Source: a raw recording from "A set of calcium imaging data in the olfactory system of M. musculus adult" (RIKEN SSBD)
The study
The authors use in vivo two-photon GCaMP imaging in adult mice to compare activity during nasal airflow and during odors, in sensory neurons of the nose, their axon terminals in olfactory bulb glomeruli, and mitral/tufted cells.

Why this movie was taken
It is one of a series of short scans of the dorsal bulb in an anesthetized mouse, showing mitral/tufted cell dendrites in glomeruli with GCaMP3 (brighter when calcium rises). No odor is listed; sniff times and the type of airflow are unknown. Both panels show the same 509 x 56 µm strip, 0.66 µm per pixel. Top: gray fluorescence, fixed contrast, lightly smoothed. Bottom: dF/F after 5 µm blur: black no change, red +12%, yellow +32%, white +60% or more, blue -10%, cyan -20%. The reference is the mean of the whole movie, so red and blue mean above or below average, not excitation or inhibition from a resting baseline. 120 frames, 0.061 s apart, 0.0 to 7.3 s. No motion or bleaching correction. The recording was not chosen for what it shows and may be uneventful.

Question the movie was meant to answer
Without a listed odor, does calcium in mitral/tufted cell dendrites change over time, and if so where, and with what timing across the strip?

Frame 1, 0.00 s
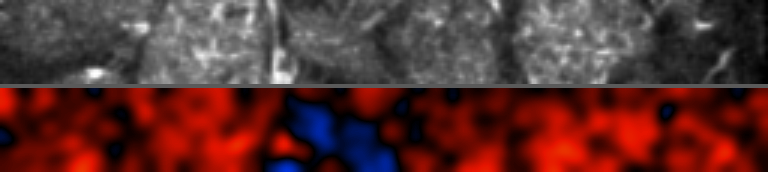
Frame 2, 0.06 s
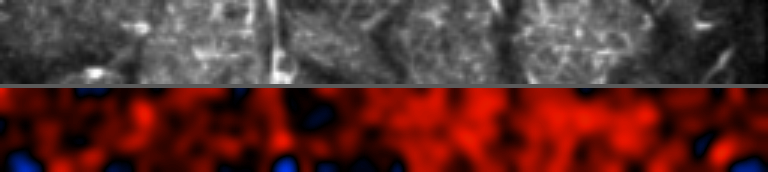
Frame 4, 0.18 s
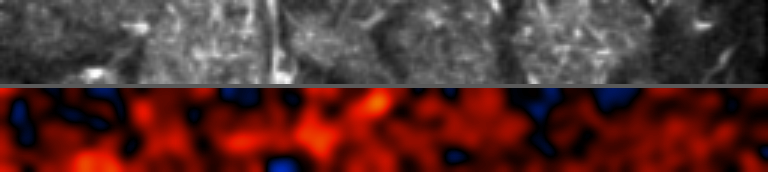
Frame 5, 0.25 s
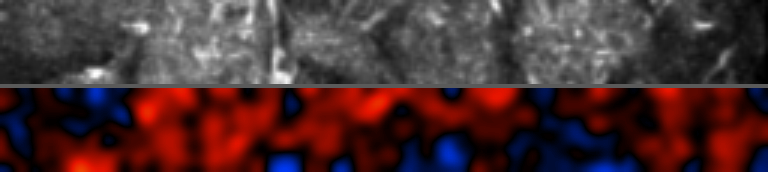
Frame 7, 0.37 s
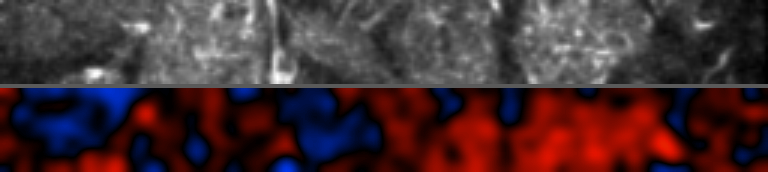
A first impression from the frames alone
Each glomerulus keeps a fixed delay in the 0.35 s rhythm, and the delays follow the order of position. Tuft calcium cycles about every 0.35 s. On average the brightest glomerulus leads, the middle follows by about 0.05 s, the dim by 0.11 s and the bright one by 0.22 s, which is also their spatial order. Over roughly 250 µm this looks like a phase gradient near 1 mm/s. Three things favour separate delays over a travelling wave: phase is nearly uniform inside a glomerulus, it steps at the borders, and the far-end glomerulus does not lag further (its 6.44 s rise comes only about 0.12 s after the brightest peaks). Frame scan skew cannot exceed 0.061 s, so it could explain the smallest step but not the whole order. Known: bulb activity follows breathing in anesthetized rodents. Inferred: receptor-specific input latency, modified by inhibition, sets each delay.

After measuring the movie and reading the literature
Neighbouring smell glomeruli pulse at different breathing phases
With no odor listed, four neighbouring glomeruli in one mouse olfactory bulb scan pulsed at a rate typical of breathing, each at its own average point in the cycle with steps near their borders, but their left-to-right order is probably chance and glomerulus-specific timing is already known.

The limits come first. There is no breathing trace, no calcium-insensitive channel and no repeat of this field, so cause, focus change and stability across scans are untested. The claim that delays follow position came out against the data.

What is seen: tufts of mitral/tufted cells pulse at 2.87 Hz, and the same line appears at 2.74 and 2.81 Hz in both other fast movies. Here 4 of 5 visible glomeruli lock cycle by cycle; the far-left one does not. The first reader's average lags hold: relative to the right glomerulus, the middle peaks 53 ms later, the dim one 119 ms later, and the left bright one 126 ms earlier, the same as 222 ms later. All three neighbour steps exclude zero and keep their sign in both halves. 'Fixed' fits only two glomeruli (16-21 ms scatter); two others scatter by 50 ms.

Phase is flat from left to right inside four of four glomeruli. It drifts from top to bottom in three of four at roughly the rate of a raster scan, somewhat shallower than exact; the dim one departs from it. The scan's slow axis is therefore vertical, and skew cannot make left-right lags. One phase per glomerulus beat straight and curved gradients in 8 of 8 held-out tests, though by only 3-7 ms over a cubic for the four. Display blur softens such steps rather than making them. Apparent lateral motion of 0.07 um exists at the rhythm; removing it keeps the sequence but shrinks the first lag from 52 to 31 ms.

The order by position fails. Phase is known only modulo one cycle, so four random phases look ordered one time in three. The far-left glomerulus and the thick process turn back, and neither other movie shows a gradient. Movie 48 does have distinct phase domains, 86 ms apart. The left glomerulus need not be late: its trough falls near the middle one's peak, so it may be suppressed, as published for some cells in clean air.

The best reading is ordinary glomerulus-specific phase of activity driven by breathing or airflow; that drive is inferred. The nearest paper opened says that Iwata and colleagues 2017, the probable but unread source, reported glomerulus-specific mitral/tufted oscillation with stable phase. Related locking and latency results are also in print. What remains is detail: a sharp average step at a border, in one strip. A two-dimensional phase map with breathing recorded, and slower breaths to separate late from inverted, would test it.

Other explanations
Travelling wave or smooth gradient (about 5%). For: a line at 1.1-1.2 mm/s beats a single phase, and a cubic comes within 3-7 ms of steps for four glomeruli. Against: steps win 8 of 8 splits, columns are flat inside glomeruli, and the far-left glomerulus and the thick process reverse the trend.

Inverted (suppressed) response in the left glomerulus (about 45% for that glomerulus; compatible with the main explanation). For: near-antiphase to the middle one; inhalation-linked suppression in clean air is published. Not tested: it needs slower or irregular breaths.

Breathing motion or focus change as the main source (about 8%). For: 0.07 um apparent motion at the rhythm; phases move by 1-14 ms on regression and the right-to-middle lag falls from 52 to 31 ms. Against: the sequence survives, and one motion source gives only two opposite phases whereas the second axis holds 29% of variance. Axial motion was not measurable; no insensitive channel.

Scan skew (about 1%): seen along y, cannot act along x if the slow axis is vertical, as 3 of 4 glomeruli indicate.

Processing or averaging: the light smoothing and 5 um blur blend across borders, so they soften steps rather than make them, and may set the intermediate phases of gaps and the thick process. Subtracting 0.7 of right-hand background moves the four phases by at most 5 ms but the far-left by 19 ms. Cycle averaging cannot create locking that passes per-cycle tests, but it does make the two loose glomeruli look fixed.

Noise: excluded for four (0 of 3000 surrogates), not for per-cycle locking of the far-left one.

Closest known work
Nearest paper opened: PMC12506969, for its summary of Iwata et al. 2017 (not readable). Same: glomerulus-specific, airflow-linked oscillation with a defined phase in mitral/tufted cells. Left as new at most: the fine detail that average phase steps within about 16 um at one border and is flat inside four adjacent tufts.

PMC7378796 (opened). Same: baseline sniff-locking in anesthetized mice; 100% of OSN glomeruli lock with warped alignment; tufted calcium peaks near 280 ms; mitral peaks spread broadly. Differs: GCaMP6f, pools of cells or OSN terminals, not steps between adjacent tufts.

PMC6768483 (opened). Same: rise timing (T90) against position across dorsal glomeruli, including pre-odor clean-air breathing; cites a posterior-to-anterior progression after odor. Differs: OSN input, millimetre scale.

PMC6397951 (opened). Same: onset latency set mainly by the glomerulus, about 150 ms spread between and tens of ms within. Differs: odor-evoked, juxtaglomerular cells.

PMC6597857 (opened). Same: clean-air inhalation excites or suppresses some superficial tufted cells. Differs: cell level; clean-air responses rare.

PMC3610170 (opened): sniff-locked odor responses under anesthesia; passages read give no odor-free phase map.

PMC13116878 (opened): stable glomerulus-specific basal activity; passages read give no phase map.

PMC8059884 and PMC8578712 (search abstracts only): diverse inhalation-linked glutamate timing onto mitral/tufted dendrites.

PMC6674088 and PMC6596515 were tried and are not in the collection.

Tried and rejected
Scan skew as the cause of the left-right order: rejected on 3 of 4 row slopes and 4 of 4 flat columns. Smooth wave, line or curve: loses in 8 of 8 held-out tests, narrowly to the cubic for four glomeruli. Lateral motion: sequence survives regression, but one lag shrinks from 52 to 31 ms. Single large events driving the two weak phases: rejected. Neuropil subtraction: no change of order among the four. Order by position as a rule: not supported. A first run of the other-movie comparison stopped on a print error and was repeated. Not run because the data cannot support it: respiration alignment, axial motion, insensitive channel, repeat of the same field, inversion against delay.

